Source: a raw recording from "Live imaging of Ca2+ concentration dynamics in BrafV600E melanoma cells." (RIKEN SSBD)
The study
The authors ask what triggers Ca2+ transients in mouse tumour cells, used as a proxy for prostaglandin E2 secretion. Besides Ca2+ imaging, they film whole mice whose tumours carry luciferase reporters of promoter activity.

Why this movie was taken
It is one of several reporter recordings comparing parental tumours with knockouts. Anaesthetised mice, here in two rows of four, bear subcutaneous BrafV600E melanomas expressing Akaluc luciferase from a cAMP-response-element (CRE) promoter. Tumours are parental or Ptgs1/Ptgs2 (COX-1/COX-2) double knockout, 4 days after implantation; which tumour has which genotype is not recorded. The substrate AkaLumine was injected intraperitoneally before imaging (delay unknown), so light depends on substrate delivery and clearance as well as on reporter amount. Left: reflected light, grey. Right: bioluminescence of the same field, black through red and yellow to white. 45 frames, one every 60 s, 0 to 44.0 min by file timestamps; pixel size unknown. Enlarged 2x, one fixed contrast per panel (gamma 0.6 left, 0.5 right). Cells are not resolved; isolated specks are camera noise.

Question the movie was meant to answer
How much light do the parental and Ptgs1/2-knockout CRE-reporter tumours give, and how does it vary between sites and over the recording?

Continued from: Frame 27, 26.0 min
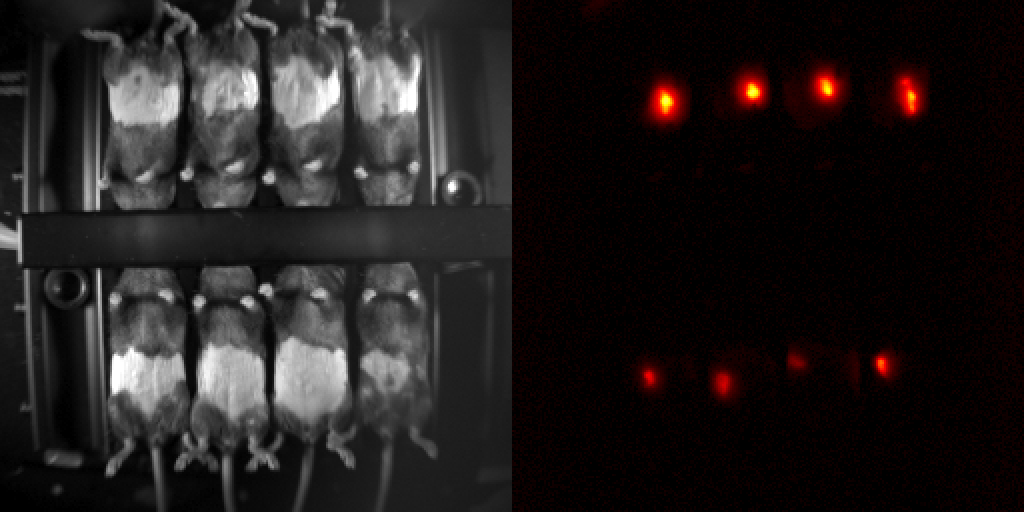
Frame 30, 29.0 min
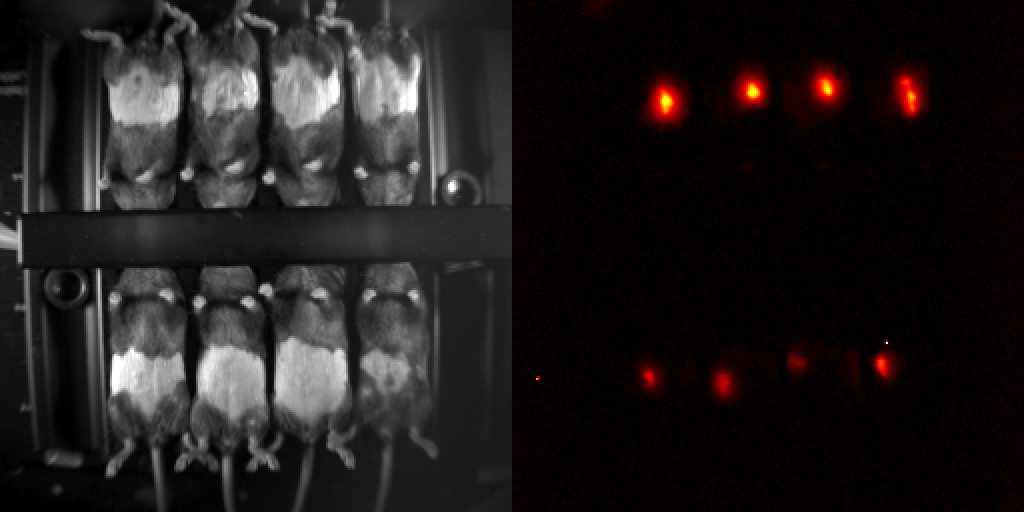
The tumours continue to fade over these three minutes, by about 9% at the second upper, 8% at the right-hand lower and 4 to 6% at the other upper tumours. The left-hand and second lower tumours also dim, whereas the third lower implant holds within its flicker. AkaLumine clearance and consumption outpacing delivery would explain a sustained fall of 1 to 4% per minute across separate animals, though gradual Akaluc loss or a fall in ATP or oxygen could contribute.

The cores are no longer saturated, so the losses at the strongest sites can be read directly. The second upper tumour has dropped to about three quarters of the first one's total light, although it led by nearly threefold at the start. Their order thus reflects substrate timing at least as much as reporter amount.

The fourth upper tumour's third peak, toward the tail, keeps its strength while the other two fade. The sharp point beside the right-hand lower tumour is camera noise, not a new cluster of reporter cells.

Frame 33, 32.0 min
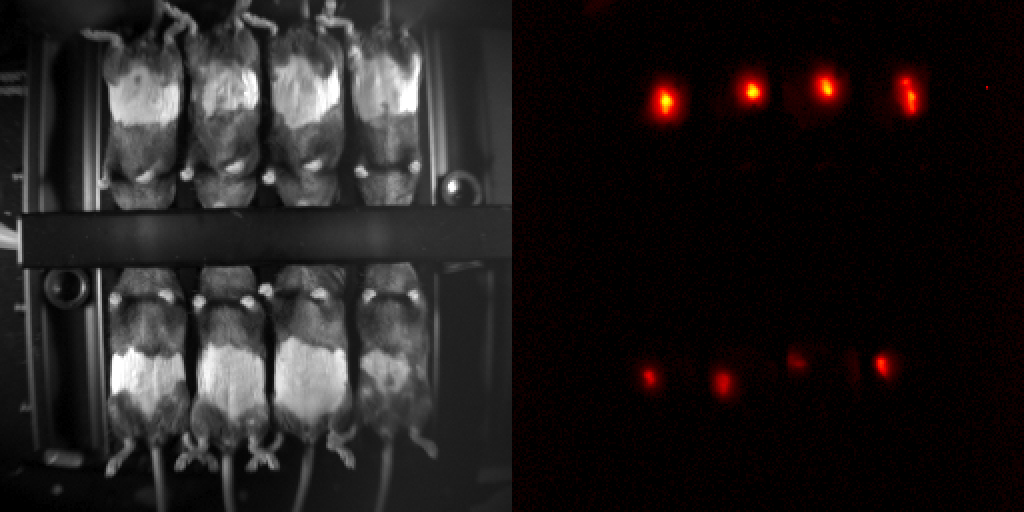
The tumours continue their steady loss of light: 7 to 11% over three minutes at all four upper tumours and the right-hand lower one. The left-hand and second lower tumours stay level within their fluctuation, and the third lower implant dips by no more than its usual flicker. AkaLumine clearance and consumption exceeding delivery remains the likeliest cause, because separate animals fall together; slow Akaluc turnover could add to it.

The flank strip on the third lower mouse is fainter too. Since 7 min the strip and the right-hand tumour it faces have each lost about two thirds of their light, so the strip is best explained as light cast by that neighbour.

The mice do not shift lastingly, so posture does not explain the decline. The first upper tumour leads the second by about a third in total light, and the third lower implant stays weakest. A shared substrate-driven decline would say nothing about COX genotype.

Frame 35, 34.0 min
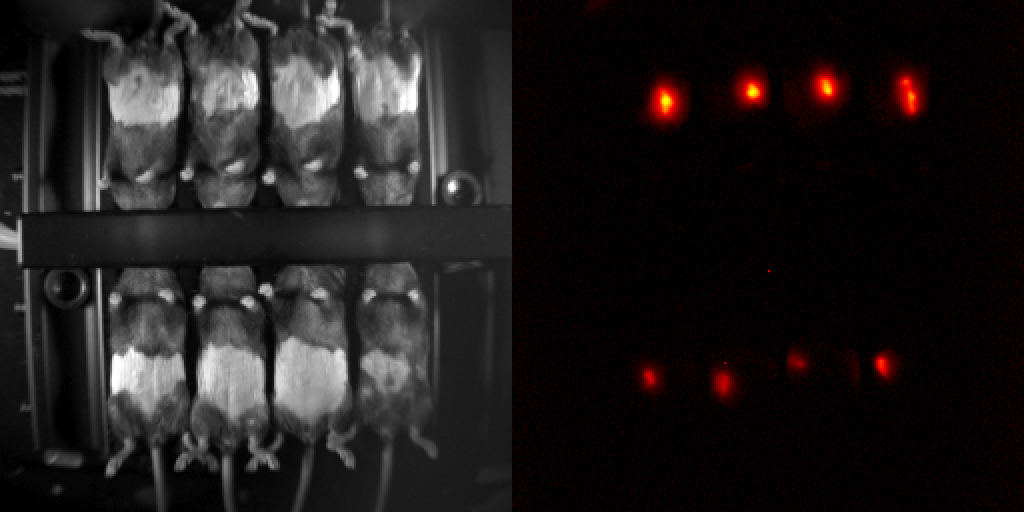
The tumours lose a little more light over these two minutes: about 6% at the second upper and about 3% at the first and third upper and right-hand lower tumours. The fourth upper tumour and the left-hand lower one hold. AkaLumine supply probably still falls modestly short of clearance and consumption, and the fall is now slower than in the first minutes after the peak.

In the lower row, the second tumour now gives about three quarters of the left-hand one's peak brightness over a broader area, and about 1.3 times its total light. It was only faint haze at the start, so these two animals have followed different time courses. Slower substrate uptake or poorer early perfusion in the second mouse would explain this better than a change in CRE activity, and an early reading alone would have underestimated its reporter.

The third lower implant brightens by about a third after its dip at 32 min, so its variation is a flicker around a steady level. It remains the weakest, still without a known cause.

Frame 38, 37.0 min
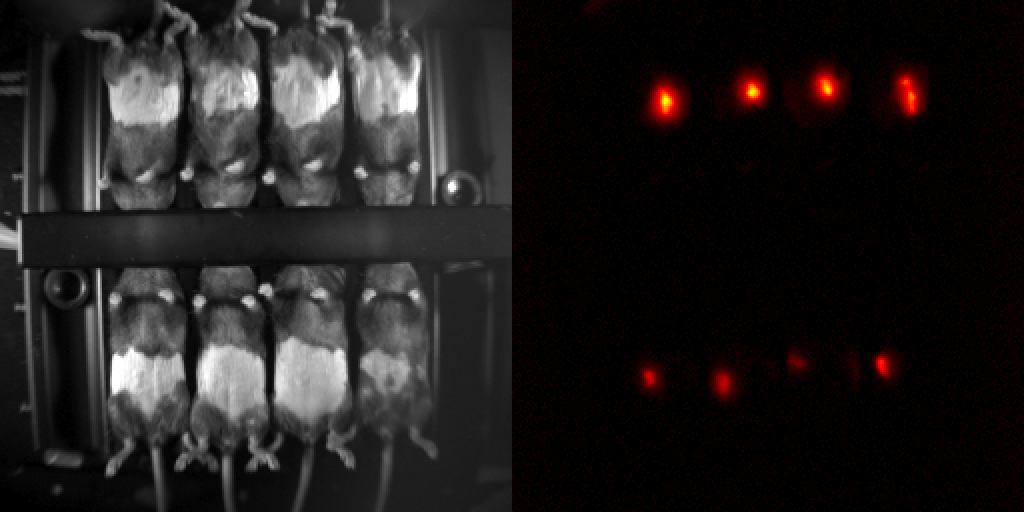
The tumours keep losing light across both rows. Over three minutes the upper four fall by 6 to 8% each, the right-hand lower by about 11% and the second lower by about 6%, while the left-hand lower stays level. Gradual AkaLumine loss from the tissues explains this best. Slow Akaluc turnover could contribute, but three minutes is short for a drop in CRE activity to show through existing enzyme.

The third lower implant looks about a third fainter than at 34 min. This tumour dimmed in the same way at 32 min and then recovered, so a single low frame does not show that its substrate is leaving. Its focus is cut off at the flank edge, and breathing may change how much of it is exposed; the swings are larger than expected from camera noise alone.

The fourth upper tumour's third peak, toward the tail, keeps its strength while the original peaks fade by about a tenth, so this part of the tumour follows a later time course. The contrast between the strongest and weakest sites persists, but it still cannot be assigned to COX genotype.

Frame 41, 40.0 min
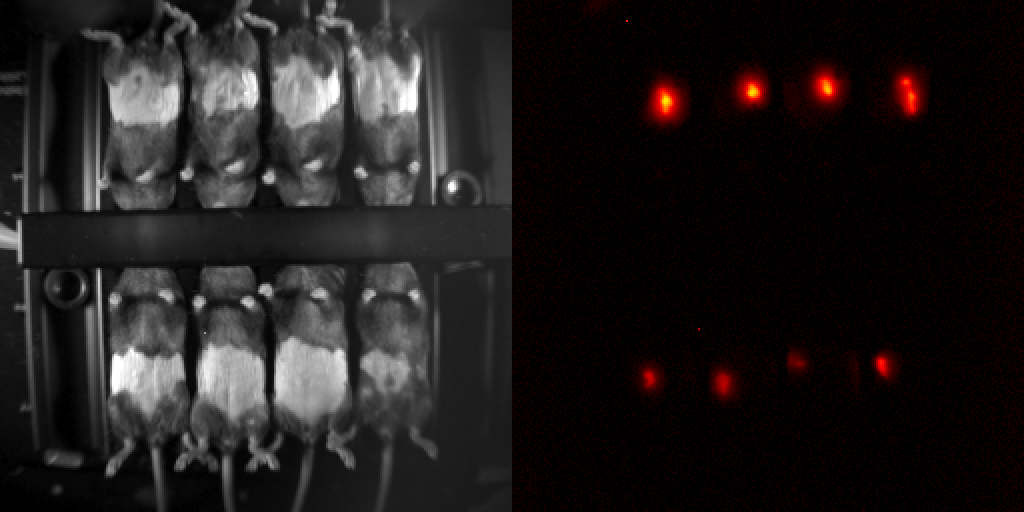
The tumours fade further over these three minutes: by about 7% at the first three upper tumours and the right-hand lower one, 9% at the fourth upper, and about 5% at the left-hand and second lower tumours. AkaLumine delivery therefore probably still falls short of clearance and consumption in these animals.

The third lower implant shows no further loss, and its dim glow looks at least as broad as at 37 min. Its low value then fits flicker around a steady level rather than lasting substrate loss. Its steadiness since about 14 min, against the fall elsewhere, and the late rise of the second lower tumour are better evidence for unequal substrate delivery than any single step.

In the fourth upper tumour the third peak, toward the tail, holds while the older peaks fade, and the two regions are now nearly alike in brightness.

The fall does not demonstrate declining CRE activity, because existing Akaluc would mask a short-lived shift in cAMP signalling and substrate loss alone could produce it. The mice breathe but keep their posture.

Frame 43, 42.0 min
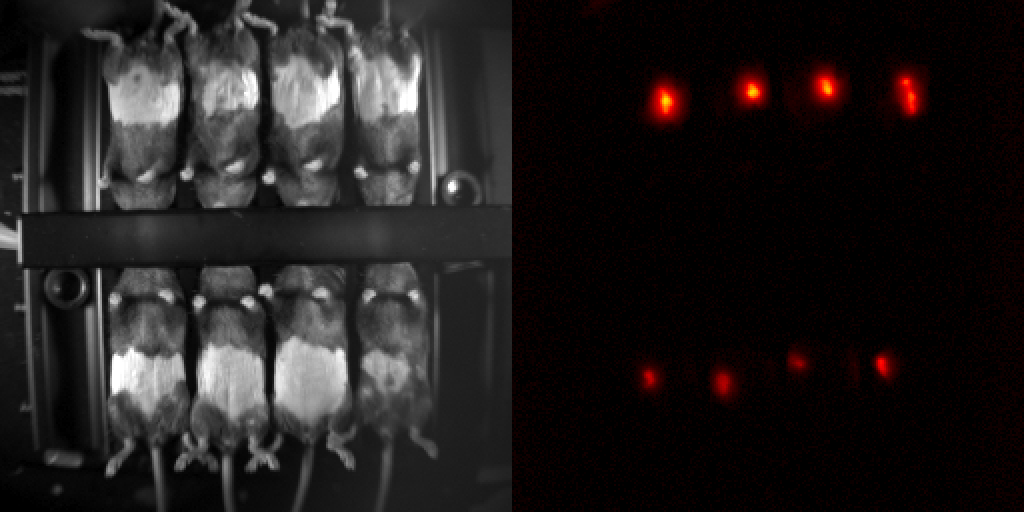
The tumours lose a few per cent more over these two minutes: about 5% at the first two upper tumours, 3% at the third, 6% at the fourth and 7% at the second and right-hand lower ones. The left-hand lower tumour also dims. AkaLumine clearance and consumption probably still exceed delivery, and the loss now runs at about 1 to 4% per minute.

The third lower implant is brighter than at 40 min by more than a third, mostly at its centre. Such back-and-forth change supports changing exposure of this small focus at the flank edge, probably with breathing, rather than a real shift in the emitting cells. The strip on the same mouse is fainter; since 7 min it and the tumour it faces have both lost about three quarters of their light or slightly more, as expected for light cast by that neighbour.

The mice keep their posture, apart from a breath that changes the shading of the third lower mouse's shoulders at 42 min. The differences between sites have outlasted loading, yet still cannot be assigned to CRE activity or COX genotype.

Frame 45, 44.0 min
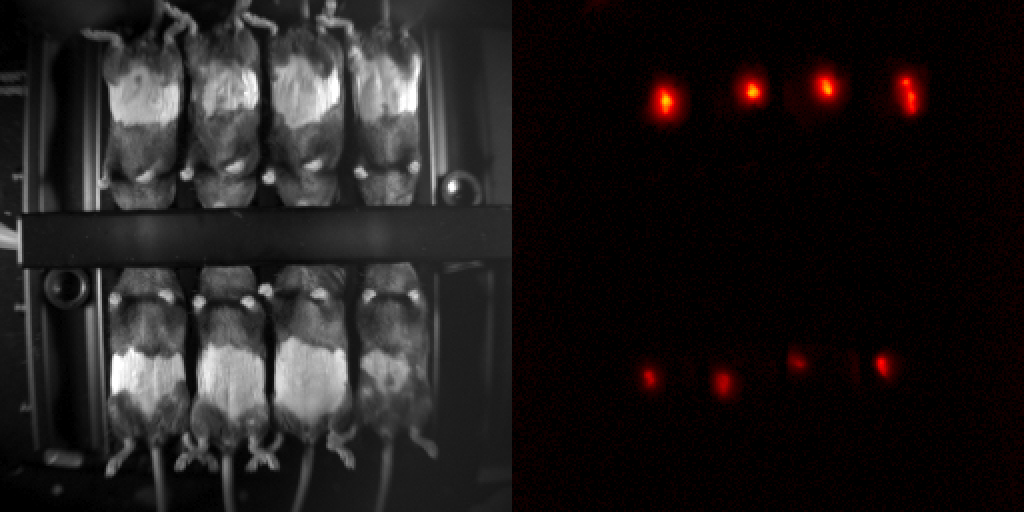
The tumours end the recording still fading slowly: the first two upper tumours lose about 5% over these two minutes, the third upper and the end lower tumours 3 to 5%, and the fourth upper about 1%. AkaLumine clearance and consumption probably still exceed delivery. The third lower mouse's shoulder fur, caught differently at 42 min, looks as before, as expected after a breath; its weak tumour stays in place and keeps its light within its flicker.

Over the whole movie, most tumours roughly doubled or nearly trebled their light, peaked between about 5 and 10 min, and then fell to between a fifth and a half of their peak. The second lower tumour peaked near 16 min and has lost about a third, and the third lower rose until about 14 min and then held. This course fits substrate kinetics acting on existing Akaluc better than changing cAMP signalling. Every upper tumour outshone every lower one throughout, and the third lower implant ends weakest. These lasting differences could include CRE activity, but reaching a verdict on COX loss would need the genotypes and a measure of reporter-cell number or a constitutive luciferase control.

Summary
Melanoma cells make Akaluc when cAMP signalling, in other systems through PKA and CREB, drives their CRE promoter. The light also needs AkaLumine, ATP and oxygen. At 0 min all four upper tumours and the two end lower tumours were clear, while the middle lower implants were faint.

The tumours then rose and fell; they did not hold a plateau. Most roughly doubled or nearly trebled, peaking at about 5 min (second upper), 7 min (third upper and both end lower) and 8 to 10 min (fourth and first upper). By 44 min they had fallen to about 50% of peak (first upper), 40% (third and fourth), 25 to 30% (end lower) and 20% (second upper, from its unsaturated rim). The second lower implant rose more than thirtyfold, peaked near 16 min and kept about 64%. The third rose more than tenfold by about 14 min and then held around that level with flicker. AkaLumine delivery and clearance probably explain most of this: after intraperitoneal AkaLumine, Akaluc light in another study peaked near 5 min and dropped rapidly (PMC8803776), and most tumours in the companion Gnaq recording also rose and fell. Akaluc turnover or tissue physiology could contribute. No change in cAMP signalling was demonstrated.

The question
The movie answers this partly. It shows relative light by site and time, but not by genotype. Each upper tumour outshone every lower one throughout, and the upper row gave about 14 times the lower row's light at 0 min and about 7 times from 8 min on. Within rows the order depended on time: the first upper tumour overtook the second in total light at about 18 min and in peak brightness at about 23 min, and the second lower matched the left-hand lower at about 16 to 18 min and then exceeded it. Because genotypes, injection delay and reporter-cell number are missing, and the brightest core is saturated until 15 min, the frames cannot show whether COX loss reduces CRE activity.

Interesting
First, the tumours follow different time courses: the middle lower implants emerge late and persist while the second upper tumour peaks early and fades most. Injection timing, local perfusion or peritoneal uptake may differ. I am confident of the difference, less of its cause. Intravenous AkaLumine, a constitutive luciferase and perfusion imaging would test this.

Second, the fourth upper tumour develops a third peak toward the tail. It is separable from about 11 min, strengthens until about 24 min and nearly equals the fading main peak at 44 min. The mouse does not shift lastingly, so a separate cell cluster receiving substrate later is more likely than a change in posture. Confidence is high for the peak, moderate for its origin. Tomography and sectioning would locate the cells.

Third, the dim glows mostly follow tumour light. The haze on the third upper mouse tracks the second upper tumour beside it rather than its own, and the third lower mouse's flank strip tracks the neighbouring tumour it faces. The ears fade similarly, and a surface beyond the mice dims with the total light. This favours reflected and scattered light over AkaLumine background, with high confidence for the strip and the upper haze and moderate for the ears. Tumour-free mice given AkaLumine would test for a small background.

